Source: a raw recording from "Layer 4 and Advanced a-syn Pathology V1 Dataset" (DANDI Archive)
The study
Alpha-synuclein preformed fibrils, which seed Lewy-like aggregates, were injected into mouse primary visual cortex (V1), and neuronal calcium was imaged there in vivo months later. The collection covers Scnn1a-Cre:GCaMP8s mice (layer 4, 3-6 months after injection) and Thy1-jRGECO1a mice at a later stage.

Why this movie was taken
It is one of many runs, a spontaneous activity run in live mouse 1461, 3 months after injection. The file does not say whether this mouse got fibrils or was a control. Two-photon imaging of GCaMP8s, targeted mainly to layer 4 excitatory neurons; it brightens when they fire and does not label aggregates. Left: fluorescence, fixed contrast. Right: same field, rise above each pixel's 30th percentile in this clip (dF/F), black 0% to white +143%; fine speckle is noise, embossed edges are tissue motion. The clip is an excerpt (raw frames 1823-2422 of 3000, 10 per second), 4 averaged per frame: 150 frames, 0 to 59.6 s, about 0.4 s apart, so fast events are blurred. Frames were rigidly aligned and smoothed; bleaching was not corrected. Scale not recorded; the picture may be rotated or mirrored. Not chosen for its content, so it may be uneventful.

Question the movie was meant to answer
Which cells change in calcium signal during a spontaneous activity run, when, and are the changes isolated or shared across the field?

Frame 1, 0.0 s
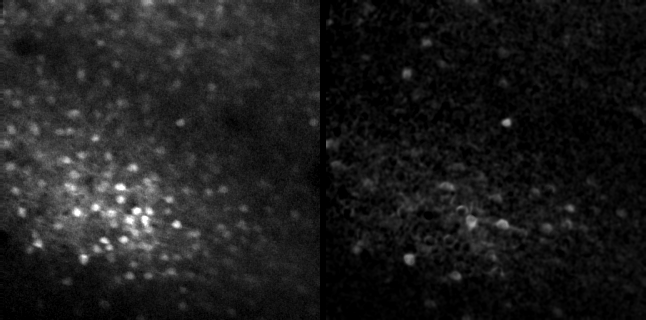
The tissue is mouse primary visual cortex, where layer 4 excitatory neurons receive thalamic input, excite one another and pass signals mainly to layer 2/3, while unlabelled inhibitory neurons hold their firing in check. When one of these neurons spikes, voltage-gated channels let calcium in, GCaMP8s binds it and brightens, and pumps and buffers then bring calcium back down over a fraction of a second to seconds. Without a set visual stimulus, firing reflects ongoing thalamic and recurrent drive and the animal's behavioural state. The run asks whether that drive recruits cells singly or together; in other work, alpha-synuclein aggregates disturb synapses and excitability, but this mouse's treatment is unknown.

At the start few somata are active, against a diffusely raised neuropil. Many somata form a dense bright group, with dimmer cells around it, yet only about half a dozen are clearly above their own baseline: two neighbours within the group, one at its edge and a few isolated cells well outside it. Strong resting brightness therefore does not mean firing here; it probably reflects expression level and focal depth. The neuropil of the group is about 10% above baseline and that outside about 6%, so many fine dendrites and axons may carry weak shared calcium that few somata follow, though focal depth could also lift it. Thin crescents on some somata are tissue motion.

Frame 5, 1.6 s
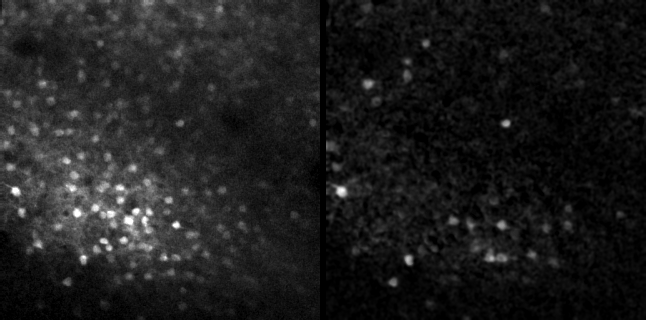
Different layer 4 neurons take turns firing, rather than the population bursting together. A cell at the group's outer margin brightens by 0.4 s, peaks near 0.8 s and fades. A second cell just below the group jumps at 0.8 s and is already falling by 1.2 s. Next, another marginal neuron lights up at 1.2 s and is brighter still at 1.6 s; thin processes rise with its soma, so calcium is entering its proximal dendrites too, probably through back-propagating spikes in a burst. An adjacent pair at the group's lower edge also rises from 1.2 s, with a faint local haze around it, which could reflect shared input or simply out-of-focus processes.

A few cells active at the start, including the isolated one far from the group, stay raised throughout. GCaMP8s falls by half in about 0.2 s in mouse brain (PMC10060165), so they probably keep spiking, though drift in focus could contribute. Most somata stay near baseline, so recruitment of cell bodies remains sparse and staggered. The neuropil doesn't: it stays about 11% above baseline in the group and climbs to about 9% outside it. This shared background could be weak calcium in many fine processes, or a depth offset, as the tissue is still moving slightly.

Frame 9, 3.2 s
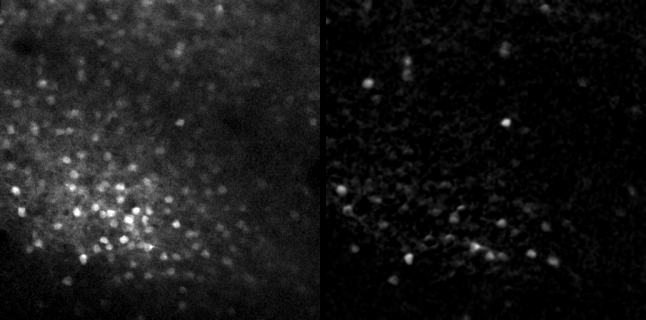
The shared background in the neuropil dies away while individual layer 4 neurons keep handing activity on. Neuropil is still about 11% above baseline at 2.4 s, both in the group and outside it, then falls to 5% by 2.8 s and almost to baseline at 3.2 s. Calcium leaving many fine processes could do this, but the tissue also shifts by a small part of a cell width over the same steps, so a depth change may contribute.

A neuron just inside the group, near the marginal cell with visible dendrites, switches on at 2.0 s, stays raised through 2.8 s and is much lower at 3.2 s, as expected for a short spike burst followed by calcium clearance. The marginal cell dips from its 1.6 s peak, recovers at 2.4 to 2.8 s and is fading at 3.2 s, so it probably fired again.

At 3.2 s a neuron beside the lower-edge pair brightens along with its thin processes, suggesting calcium entry into soma and proximal dendrites. It sits where I noted the haze at 1.6 s, so that haze was probably partly this cell or its processes rather than input shared with the pair.

The far isolated cell stays high, supporting sustained firing. Crescents at 2.0 and 3.2 s are motion.

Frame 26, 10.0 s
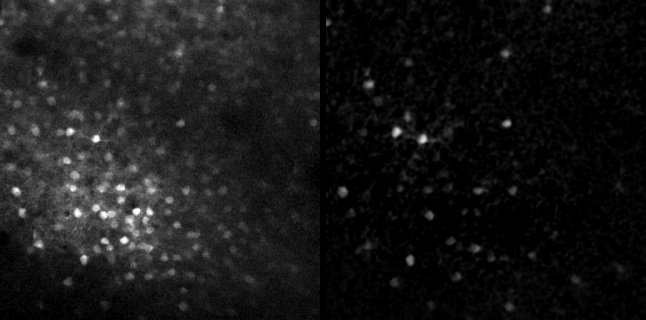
Two neighbouring neurons at the group's upper edge become strongly active between 8.8 and 10.0 s, the clearest near-coincident recruitment in this interval. The one nearer the far flank leads: it is already rising at 8.8 s, about 0.4 s before its partner, and both build up over a second or more, which suits a run of spikes better than one burst. A thin process brightens beside one of them, consistent with spike-driven calcium entry into its dendrites. Shared thalamic or recurrent input could recruit both, or the leader could help drive its partner, but one event can't exclude coincidence.

Before this, the lower-edge neuron with bright processes stays high through 6.8 s, then fades by 8.8 s, probably because it spiked repeatedly before calcium clearance won. The far isolated cell declines gradually from 4.4 to 7.6 s without returning to baseline, then recovers by 9.2 s; that suits spiking that slows and quickens again better than decay after one burst, though focus drift remains possible.

At 8.8 s a haze surrounds a few modestly active cells on the group's side facing the sparser tissue, and it is gone by 10.0 s. This is probably brief local neuropil or out-of-focus activity; the rest of the field doesn't join in.

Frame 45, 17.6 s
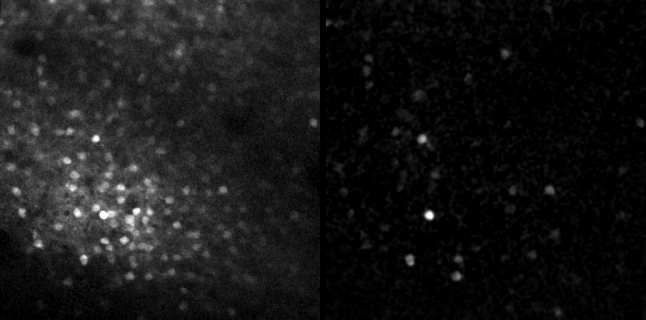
One layer 4 neuron in the middle of the group fires a strong, separate burst. It holds a modest signal through 15.2 s, climbs over about a second to the strongest rise in the field by 16.4 s and stays high at 17.6 s. Its neighbours don't rise with it, so this looks like cell-specific drive rather than a local volley.

The upper-edge pair gives mixed evidence for shared input. Both are strong at 12.4 s, when the left one recovers from a dip at 11.2 s, but it then fades while its partner stays bright to 16.4 s. They may share some input, but their firing clearly separates afterwards.

Toward the sparser side, two neighbours behave more alike. They rise together at 11.2 s, where the haze stood at 8.8 s, ease together by 12.0 s and rise together again at 12.8 to 14.0 s. Repeated joint rises fit input shared by this pair, or one cell exciting the other, although small tissue movements at several of those moments leave some doubt. As they fade, an isolated neuron farther out appears at 15.2 s. Fine texture across the group at 12.4 s could be weak neuropil activity, but embossing at 13.6 s makes motion a likely contributor.

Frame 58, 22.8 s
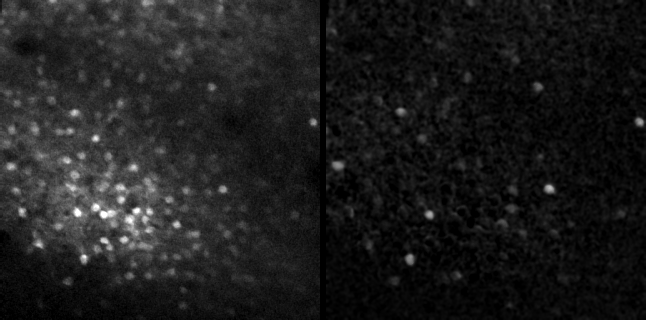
Activity passes from the mid-group neuron to several widely spaced cells. The mid-group neuron stays near its peak through 19.2 s, then falls to a lower level by 21.2 s without reaching baseline. A drop over about two seconds to a lasting plateau suggests it slows its firing rather than stopping. A neuron at the group's upper edge fades more gradually, while one on its lower margin strengthens at 18.4 s and stays high, so these cells clearly don't share one time course.

From 21.2 s, an isolated neuron on the sparse side recovers from a dip, a cell on the group's far flank switches on, and a third in the sparse tissue rises by 22.0 s. Another above the group is clearest at 22.8 s. Common thalamic or state-related drive could recruit them loosely, but their onsets are staggered.

At 22.8 s a weak rise spreads across the field, the first hint of broad neuropil activity in this interval. Crescents within the group show motion too, so a focus shift could explain it.

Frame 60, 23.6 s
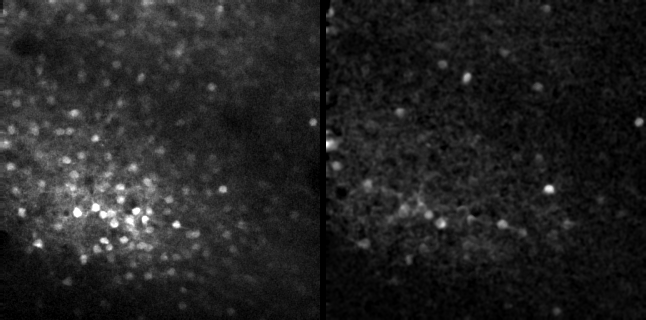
Calcium now rises across most of the field at once: neuropil brightens from 23.2 s and by 23.6 s stands about 18% above baseline in the dense group and 14% outside it. The weak rise I noted at 22.8 s was therefore the start of a broad event. In other mouse V1 work, in layer 2/3, neuropil signals rise and fall together over hundreds of micrometres (PMC5519560), so many dendrites and axons here are probably sharing thalamic, recurrent or state-related drive. The tissue slides by about a third of a cell width between 22.4 and 23.6 s, which suggests the animal moved; a change of depth could add to the brightening.

Thin branching processes stand out beside the mid-group neuron, consistent with calcium in individual dendrites. Somata still follow their own courses. A neuron next to the mid-group cell switches on only at 23.6 s, while the mid-group cell holds steady. The lower-margin neuron, raised until now, eases step by step, so its spiking is probably slowing. On the far flank one cell stays raised as another just above it starts at 23.2 s and becomes strong. A cell in the sparse tissue rises over the same steps, and the isolated neuron climbs to its peak.

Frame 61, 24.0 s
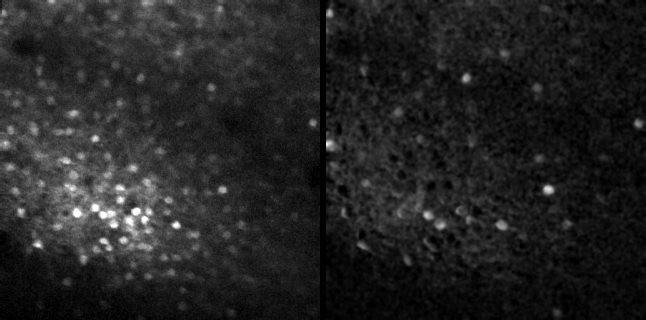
The broad calcium event reaches its height: neuropil stands about 18% above baseline in the dense group and 16% outside it, the strongest field-wide signal so far. Many somata in the group look dark against it, but they haven't fallen below their own baselines. They simply rise less than the fibres around them, so the signal lies mostly in dendrites and axons, and most cell bodies aren't firing strongly with it. Dark cell bodies also show that this isn't just a uniform gain in brightness.

The tissue moves by about a tenth of a cell width during this step, enough to turn some somata into crescents and blur the branching processes beside the mid-group neuron. Brain motion often accompanies body movement or arousal, and this event could be arousal-linked input, but behaviour isn't shown. A small shift of depth remains possible too, since axial shifts of several micrometres occur in behaving mice and alter fluorescence (PMC7318612).

The isolated neuron, the bright cell in the sparse tissue and the cell next to the mid-group neuron stay high, consistent with sustained, cell-specific activity.

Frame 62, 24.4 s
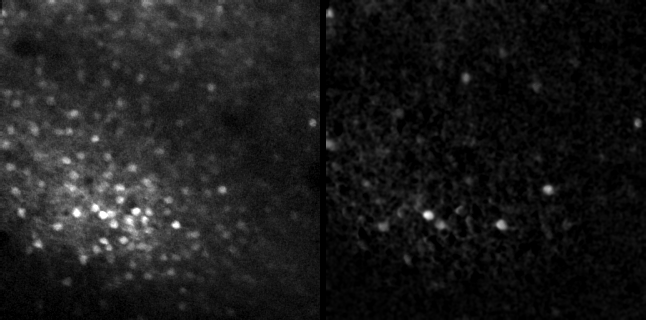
The broad neuropil event collapses within one step, from about 18% to 7% above baseline in the group and from 16% to 6% outside. The tissue lies in almost the same lateral position as at 24.0 s, so sideways motion doesn't explain the fall. GCaMP8s loses half its signal in about 0.2 s in mouse brain (PMC10060165), fast enough for calcium to clear from thin dendrites and axons once their drive stops; a brief depth change is the main alternative. Somata that looked dark merge into the quieter background rather than recovering, since they were never below baseline. A faint trace of the branching processes remains.

Against this background, two adjacent mid-group neurons diverge: the one nearer those processes brightens while its neighbour dims slightly. Opposite changes in touching cells are hard to get from one shared shift, so the first probably fires more as the second slows. A neuron toward the group's far flank also brightens across its whole soma, suggesting new spiking, though one step can't exclude refocusing. The sparse-facing marginal cell stays high, while the isolated neuron and the bright cell in sparse tissue dim somewhat.

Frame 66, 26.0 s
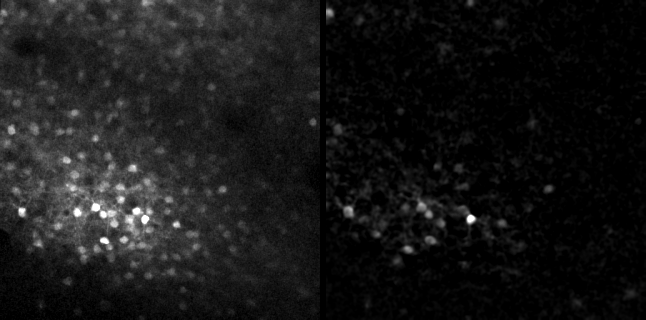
Several layer 4 neurons within the dense group now switch on in close succession, a more local recruitment than the broad neuropil event at 24.0 s. From 24.8 s, two lower-edge cells and one on the group's sparse-facing side brighten as neuropil in the group climbs back to about 12%, twice the rise outside it. The sparse-facing cell becomes the strongest in the field by 25.2 s and stays bright, with a thin process below it, suggesting repeated spiking and calcium entry into a dendrite. A far-flank neuron follows at 25.2 to 25.6 s. Local recurrent excitation, or thalamic input confined to this patch, could recruit them.

The tissue slides back by about a third of a cell width between 25.2 and 26.0 s, and the haze largely fades over those steps while these somata stay raised. Their signal therefore isn't tied to the displaced position or a general lift in brightness, though a lasting change of depth isn't excluded.

Cells active earlier decline: the mid-group neuron, the marginal cell and those in sparse tissue, probably as their spiking slows. A third cell beside the mid-group neuron emerges by 25.6 to 26.0 s where the branching processes lay, so some of those may be its own dendrites.

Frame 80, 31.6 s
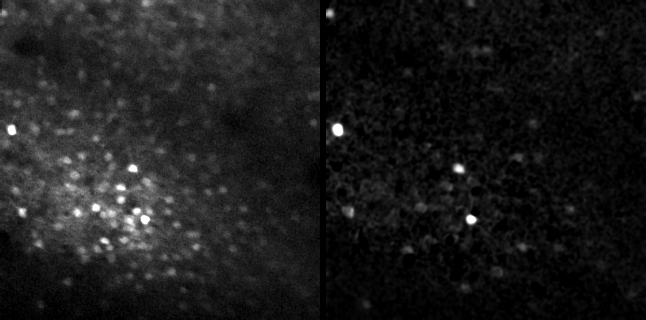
The shared recruitment seen near 26 s breaks up, and activity narrows to three widely separated neurons. The sparse-facing cell stays strongly raised throughout, now more than six seconds after it became the field's brightest, so it probably keeps spiking; at the display ceiling, rate changes would be hidden. The mid-group cells mostly fade by 28.0 s and the two lower-edge cells more slowly, consistent with reduced spiking and calcium clearance.

Two other neurons climb over several seconds. One at the group's upper edge rises gradually from about 26 s, while one on the upper far flank, modestly raised since 25.6 s, climbs steeply from 27.6 s and overtakes it. Such ramps suggest repeated spikes adding calcium faster than it is cleared, rather than one burst. Slow shared or state-related drive could explain the overlap, but cells between them don't follow, their onsets differ, and by 31.6 s the upper-edge cell dims slightly while the flank cell holds its peak.

Weak haze at 28.8 and 31.6 s is poor evidence for a network event: some somata are below baseline at 31.6 s, so focus or motion probably contributes.

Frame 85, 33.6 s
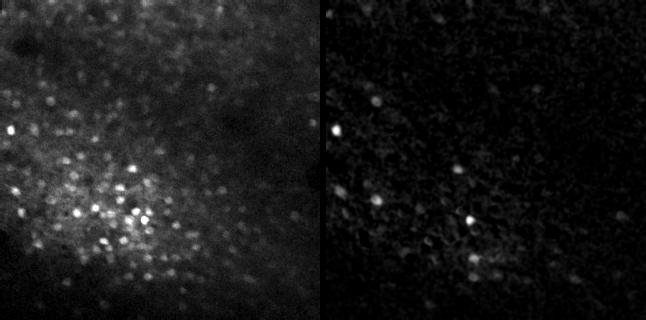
A sudden movement of the tissue coincides with a loosely shared recruitment of a new set of layer 4 neurons. Between 31.6 and 32.0 s the tissue jumps by about a third of a cell width and neuropil rises to about 11% above baseline in the group and 10% in the sparse tissue. A lower-edge neuron begins to brighten with a neighbour, and by 32.4 s two neurons on the group's far side and another above them are also raised. Both far-side neurons fired one after the other near 1 to 3 s, so this looks like the same local cells being recruited again. Arousal-linked, thalamic or recurrent input could push this subset to fire. The haze has roughly halved by 32.8 s while the somata stay up, so a general brightness lift doesn't explain them, though a depth shift could contribute to both.

Their courses then differ: the brighter far-side cell peaks around 32.4 to 32.8 s and eases, whereas the cell above them holds steady. The upper-edge neuron fades most among the earlier three; the flank neuron, at its peak at 31.6 s, now declines modestly, probably as both slow their spiking. Crescents at 33.2 and 33.6 s are motion.

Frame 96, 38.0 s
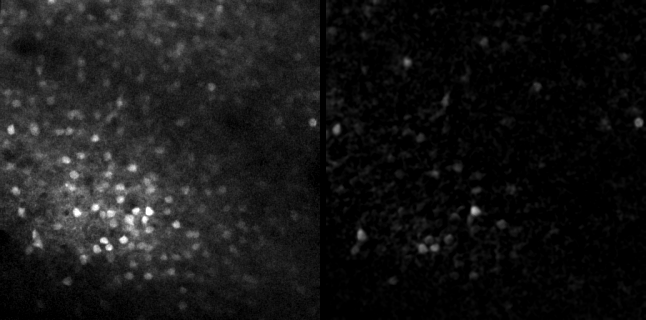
Activity passes from the old set to new cells, most clearly between two neighbouring neurons. The sparse-facing neuron, high since about 25 s, fades from 33.6 s, while the cell beside it emerges by 36.0 s and is the field's strongest at 38.0 s. Their opposite courses suggest separate firing, although the handover doesn't show that one drives or inhibits the other. The brighter far-side neuron rebounds at 34.4 s, so its earlier easing wasn't the end of its activity; it is near baseline by 36.0 s, probably because spiking stopped and calcium cleared.

A neuron near the lower far flank stands out with its processes from 36.0 s, consistent with calcium entering proximal dendrites, but embossing at 36.0 to 37.2 s means refocusing could contribute. At 38.0 s, four adjacent lower-edge neurons rise together modestly. Shared local input is plausible, but most of the group doesn't join, and a focus change isn't excluded. A separate neuron above the group stays active from 34.4 s.

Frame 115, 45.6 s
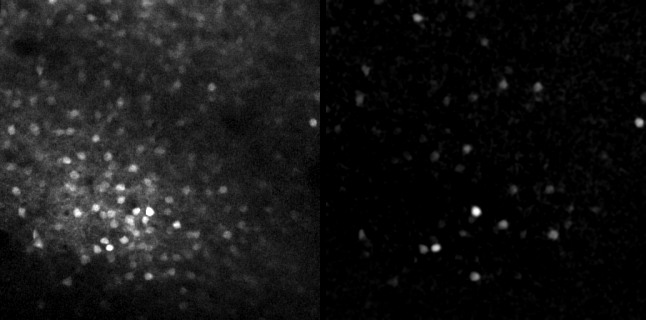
Two layer 4 neurons come to dominate on separate schedules, while more cells in the sparse tissue join in. The neuron that was strongest at 38.0 s falls to less than half by 39.2 s, stays modest through 42.0 s, then leaps to the display ceiling within one step at 42.4 s and stays strongly raised. Its calcium had largely cleared, so this is probably a second, more sustained spiking episode; it survives the motion at 43.2 s.

The four lower-edge neurons part company: one becomes strong by 40.4 s and stays so, two fade, and the strong cell's partner stays modest except for a brief burst at 44.8 s that is nearly over by 45.6 s. That weakens my suggestion of shared input, especially since the fading cells turn to crescents at 43.2 s.

Weak haze at 41.6 s is gone by 42.0 s. From about 44 s more cells outside the dense group are raised than at any time since the clip began. One far above the group appears by 44.4 s and another below it strengthens at 45.6 s, each on its own schedule, so recruitment is again cell-specific. The isolated neuron at the field's edge has recovered by 40.4 s and stays high, consistent with continued spiking.

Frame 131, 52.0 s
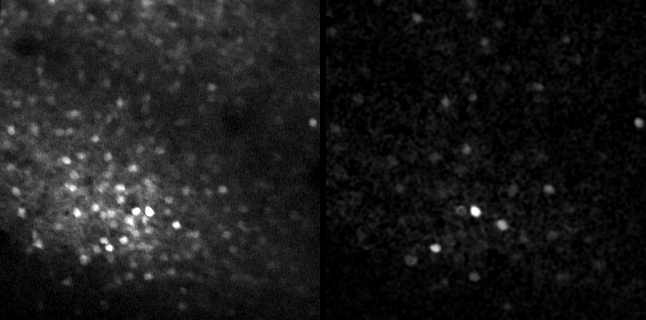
Activity in the dense group now rests on a few persistently firing layer 4 neurons, while most scattered cells quieten. The dominant neuron stays at or near the display ceiling, now nearly ten seconds after it returned there, with dips around 48.8 and 51.2 s that may be motion or slower firing. The strong lower-edge cell also remains raised. Both probably keep spiking, because calcium from one burst should have cleared by now.

A neuron on the sparse-facing margin behaves differently: it rises by 46.8 s, weakens by 48.8 to 50.4 s and rises again by 50.8 s, suggesting two bouts of firing. Motion at 46.8 and 50.8 s may exaggerate the swings, but the high signal persists at 47.6 and 52.0 s. The dominant cell's immediate neighbour gains a weak ring from 50.0 s, consistent with modest calcium in cytoplasm around a GCaMP-poor nucleus, though edge motion or spill-over could contribute.

The strong lower-edge cell's partner fades, so the pair also separates. Weak haze at 52.0 s brings no matching recruitment of somata.

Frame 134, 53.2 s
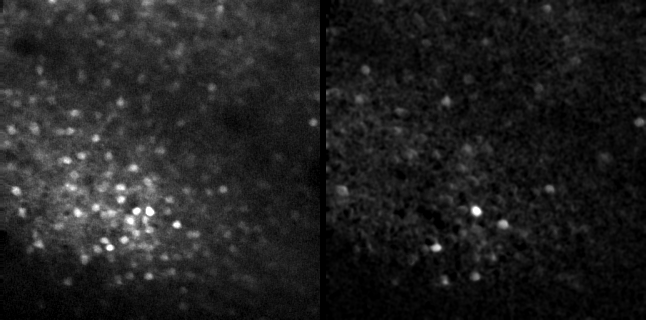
A second broad calcium event builds as the tissue moves, while the same few layer 4 neurons keep firing through it. By 53.2 s neuropil stands about 13% above baseline, as strongly outside the dense group as within it, and the tissue has slid by about a quarter of a cell width since 52.0 s. As at 24.0 s, many somata look dark or crescent-shaped, but nearly all of them are at or above their own baselines; they are simply rising less than the fibres around them. Arousal-linked or thalamic input to dendrites and axons fits this, and movement of the animal would explain why both changes arrive together. A depth shift could still add to the haze.

The dominant neuron, the strong lower-edge cell and the sparse-facing marginal cell stay raised, while the isolated cell at the field's edge declines slowly. The dominant cell's neighbour loses its even ring and becomes a crescent, so the cytoplasmic calcium I suggested at 52.0 s is less certain.

A far-flank neuron brightens across its soma at 53.2 s, and one below the group emerges from 52.4 s. Both are candidates for new spiking, though they need to persist once the tissue settles.

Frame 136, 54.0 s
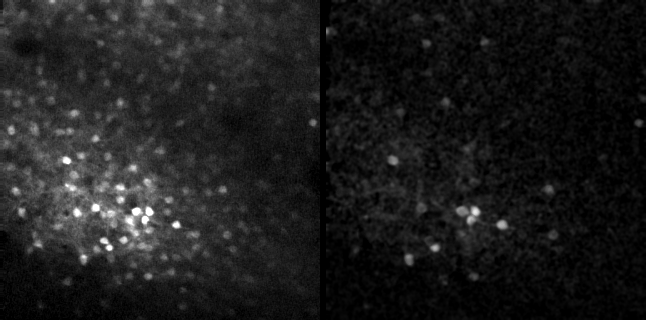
Three touching layer 4 neurons are now active together, as two cells beside the dominant neuron join it. Its immediate neighbour goes from a partial rise at 53.6 s to a filled soma at 54.0 s, and the cell just below both switches on in that last step. By its position this lowest cell is the sparse-facing neuron that dominated the field from about 25 s, silent in between. Shared local input could recruit them, or one could help excite another, but the dominant cell dims from the display ceiling as they rise, so all three don't share one time course.

Elsewhere in the group, a neuron on its upper side and another on its lower margin switch on at 53.6 s and persist. The separate sparse-facing marginal cell stays strong, with a thin process beside it, and fine processes appear in nearby neuropil, consistent with calcium in dendrites or axons, though refocusing could also reveal them.

Neuropil has eased outside the group but is still about 11% up within it. The tissue lies about a third of a cell width from where it was at 52.0 s, so refocusing may help these cells appear. The far-flank candidate from 53.2 s is nearly gone and the one below the group has nearly faded, so both were probably brief activity or refocusing rather than sustained spiking.

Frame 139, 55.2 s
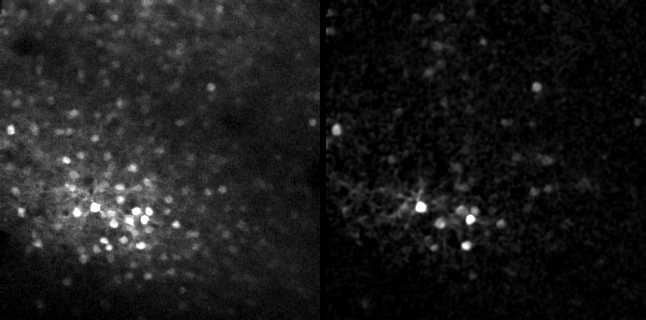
A neuron in the middle of the dense group fires the most striking burst of this interval, and calcium reaches well beyond its soma. It is faint until 54.4 s, brightens at 54.8 s and hits the display ceiling at 55.2 s, with several thin processes radiating from it. These are probably its proximal dendrites, filled by back-propagating spikes, although settling after the motion at 54.4 to 54.8 s may sharpen them.

The touching trio splits: the lowest cell reaches the ceiling by 54.4 s and stays there, while the long-dominant neuron and its other neighbour dim. Any shared input was therefore brief or unequal.

New recruitment is scattered. A lower-edge neuron switches on at 54.8 s, while a far-flank cell and one in the sparse tissue strengthen through 55.2 s. Loosely shared drive is possible, but the sparse-facing cell and the upper-side and lower-margin neurons recruited at 53.6 s fade meanwhile, so most of the group doesn't join.

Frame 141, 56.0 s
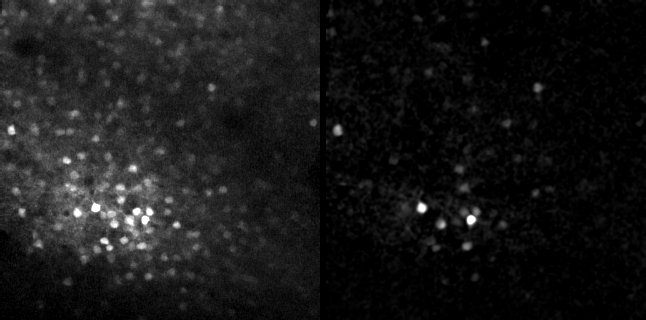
The mid-group burst is now being cleared, and calcium leaves the neuron's fine processes before its soma. The radiating processes weaken by 55.6 s and all but a short stub is gone by 56.0 s, while the soma stays near the display ceiling. Thin dendrites have more membrane for their volume, so pumps empty them faster. The soma could be lagging or still spiking. Because the tissue shows little new embossing, this supports a real dendritic calcium signal at 55.2 s, although the texture around the cell fades too, so a small focus change or falling neuropil activity could contribute.

The lowest cell of the touching trio holds at the ceiling while its two partners stay modest, consistent with continued firing in just one of them. The lower-edge neuron recruited at 54.8 s fades steadily, as after a brief burst. Two neurons above the trio become slightly clearer by 56.0 s, but the group isn't recruited together. The far-flank and sparse-tissue cells stay raised, somewhat dimmer.

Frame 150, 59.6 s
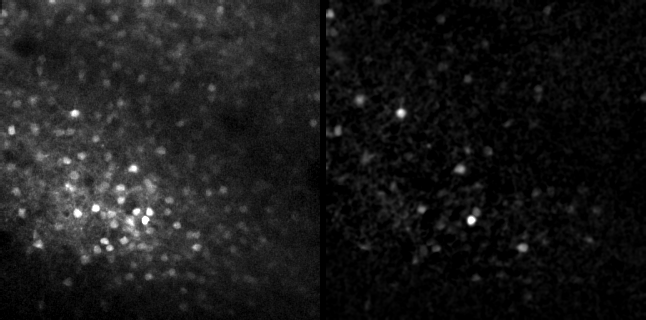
The mid-group neuron's firing tapers off while the lowest cell of the touching trio keeps going. The first holds near the display ceiling until 57.2 s, then falls to about half by 58.8 s and a third of its peak by 59.6 s. GCaMP8s itself halves in about 0.2 s in mouse brain (PMC10060165), so a fall this slow suggests spiking that slows over two seconds rather than stopping at once. A thin process stands out above it again at 56.8 s, so the soma was probably still spiking rather than merely lagging its dendrites, as I allowed at 56.0 s. The trio's lowest cell has now stayed at or near the ceiling for over five seconds, while one partner fades and the other stays modest. The upper-edge neuron above them climbs slowly.

New recruitment is again scattered. A neuron above the group is modestly raised from 58.4 s and jumps at 59.6 s, its blurred neighbour climbs slowly from 56.8 s, and a lower-margin cell is clear by 59.2 s. The far-flank and sparse-tissue cells fade meanwhile. The clip ends with mostly cell-specific, staggered firing of somata and little shared neuropil signal; shared recruitment through the clip was brief, partial and often hard to separate from motion.

